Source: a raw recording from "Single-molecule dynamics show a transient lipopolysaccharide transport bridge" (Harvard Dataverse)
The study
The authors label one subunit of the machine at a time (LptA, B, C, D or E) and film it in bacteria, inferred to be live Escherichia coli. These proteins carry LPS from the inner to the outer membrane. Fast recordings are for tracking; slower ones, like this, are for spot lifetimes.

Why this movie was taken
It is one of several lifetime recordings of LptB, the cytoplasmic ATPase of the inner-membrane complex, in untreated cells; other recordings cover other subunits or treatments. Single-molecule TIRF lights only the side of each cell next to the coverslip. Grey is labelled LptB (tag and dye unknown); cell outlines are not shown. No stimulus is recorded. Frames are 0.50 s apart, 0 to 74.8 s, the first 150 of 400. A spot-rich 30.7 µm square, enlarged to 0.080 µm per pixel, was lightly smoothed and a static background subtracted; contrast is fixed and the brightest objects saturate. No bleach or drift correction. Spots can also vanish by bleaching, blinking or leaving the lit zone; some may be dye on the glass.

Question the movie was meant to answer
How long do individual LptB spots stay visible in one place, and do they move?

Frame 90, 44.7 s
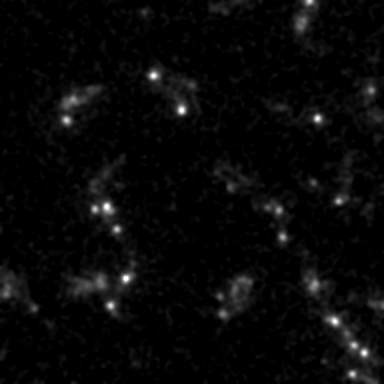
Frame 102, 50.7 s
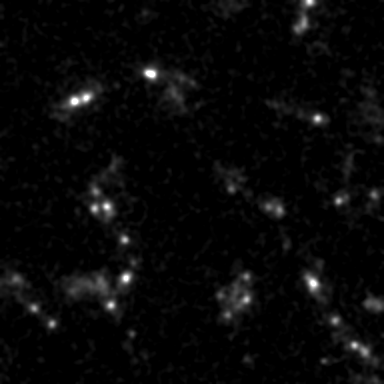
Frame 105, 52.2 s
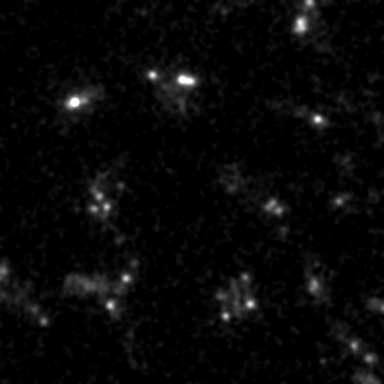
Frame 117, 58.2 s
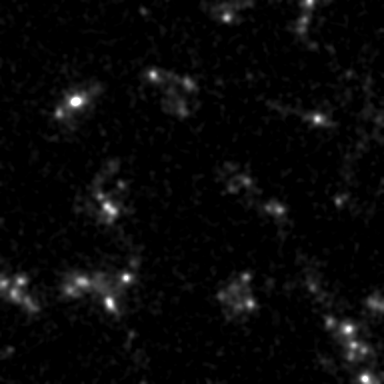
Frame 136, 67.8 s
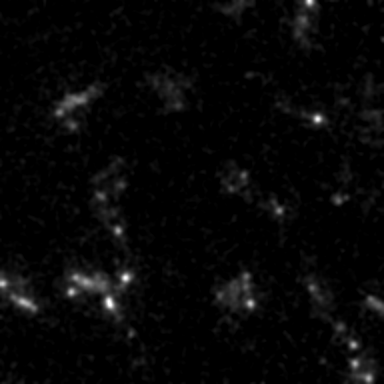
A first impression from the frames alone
The mobile LptB streak seems to thin while the focus is bright and to return when the focus goes. Seen: the cell shows a clear streak at 44.7 s, only a weak tail beside the saturating focus at about 53 to 58 s, then a clear full-length streak again at 67.8 s when the focus is lost. Inference: if the summed cell signal is conserved, labels were gathered into the focus and then released, which bleaching cannot do. That would separate release from bleaching in a single cell. Display saturation and glare around the focus could make the streak only seem weaker.

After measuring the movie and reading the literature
No clear draining of cell by LptB spot
In one bacterium the faint moving LptB signal beside a bright, still spot does look weaker while the spot is present, but the change is no larger than that signal's ordinary ups and downs, the weakened end does not recover when the spot goes, and 157 similar events in six movies show no sign of draining and refilling.

LptB either diffuses along the inner membrane, blurring into a streak at 0.5 s per frame, or stands still when its complex is held. The first reader proposed that one cell shows exchange between these states: the streak drains into a bright focus and refills when it goes.

What cannot be tested comes first: nothing in this recording separates release from bleaching. TIRF lights one side of the cell, so a molecule taken from or released into the unlit membrane changes the visible total just as switching on or bleaching would.

The tests that could be run do not support exchange. In this single cell the focus is clear. The north-east tail is indeed weaker beside it, and correcting for glare makes this clearer: 34.8 grey levels before, 25.0 in mid-hold. The corrected whole streak even dips and rises in the claimed direction. That counts against my reading. But steps as large occur by themselves before the focus exists: 33% of earlier windows fall as far as at formation, and 22% rise as far as at loss. The weakened tail barely changes at loss, 21.8 to 23.7. The later rise lies at the other end, and began during the hold.

Conservation fails. The corrected cell total goes from 47k to 74k and back to 55k, with the focus, though these steps are only 1 to 3 standard deviations of the cell's own noise. A perfect exchange within the visible membrane would keep it flat.

Other cells do not rescue the idea. Against random times in the same regions, the rest of the cell fell at 34 of 66 onsets and rose at 28 of 68 losses in five other movies, about chance; in the main movie it was 5 of 23 and 8 of 20. A transfer injected into the same events went the expected way in 53 of 66 and 50 of 68. One LptB movie leaned towards exchange (10 of 15, 11 of 18), without significance.

The visual impression has simple contributors. Frame 90 contains a separate bright spot, and frame 136 outshines the next two frames in the streak as a whole. A saturating focus makes a faint tail look fainter. Saturation, background clipping and excerpting could all exaggerate the contrast.

Focus brightness is compatible with one to a few labels, but it scatters too much to count them.

The source paper could not be read; the record is silent. The nearest paper opened shows real redistribution, with compensating loss elsewhere, in B. subtilis. Nothing is left here as established and new.

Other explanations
1. Labels gathered from the visible streak and returned, total conserved: about 8% (1 cell). For: corrected streak dips and rises. Against: total is not flat; uncorrected arm steps -2.3k, +2.0k, -1.1k against full-transfer predictions of -7.5k, -7.5k, +10.6k; glare correction brings the steps nearer to those predictions, so a partial transfer is not excluded; events in six movies do not show it.
2. Cause of the loss, a sub-question left open: release into the whole membrane including the unlit side (about 35%), bleaching or blinking (about 50%), other or leaving the lit zone (about 15%). Total falls in all of these. Median intensity falls from 29.7k to 17.5k, but frames 130-131 return to 24-28k, so clean bleaching steps are not shown.
3. Glare from the focus: real. Off-axis signal at 14-17 px is 7.5 before, 14.5 in frames 103-116 and 7.8 after. It adds to the tail, so it hides thinning rather than creating it. This corrects my first draft, which relied on uncorrected values.
4. Labels entering the SW end independently: seen as a SW rise during the hold that persists; correlates with focus brightness (rho 0.41, p 0.007, autocorrelation ignored), which glare or joint arrival could cause.
5. Drift: not supported; focus position SD 0.4-1.2 px within windows.

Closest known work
PMC12153297, passages opened, nearest opened: in B. subtilis, bleached EpsE-GFP puncta recover while other puncta of the same cell lose signal. Same: exchange judged by redistribution within a cell. Differs: species, protein, deliberate bleaching, and there the compensation is seen. Left as new here: nothing established.
PMC11940910, passages opened: penicillin-binding proteins in mobile and static states; dwell times called underestimates because of bleaching. Same caveat, different proteins.
PMC11458178, passages opened: LptB2FG conformations in vitro; cites the source paper.
PMC9997658 (ExTrack), abstract only: immobile-diffusive transitions from tracks.
PMC10842706, source paper, not openable: the title reports a transient bridge; finite LptB holds are expected from it (inference).

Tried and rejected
First draft's 'no thinning' conclusion: rested on tail values not corrected for glare, and is withdrawn. First event test without a fade control suggested small falls at onset in the other LptB movies (arm CI -2.7k to -0.1k); with random-time control the CI is -1.6k to +1.9k. Low-percentile streak level (NE 28.0, 27.9, 28.1, then 19.7) looked flat but is uncorrected for glare. Template fit coefficient mixes with focus wings. First PSF fit failed. Injecting full transfer in quiet frames put 84% of placements below the observed uncorrected -2.3k: moderate power, lower after glare correction. Null windows overlap, so their percentages are descriptive.
Data processing: 8-bit saturation, clipping of background to zero, static background subtraction, smoothing and showing single excerpted frames could produce the visible contrast; no projection was used. Raw frames were not available; the excerpt is the first 150 of 400.

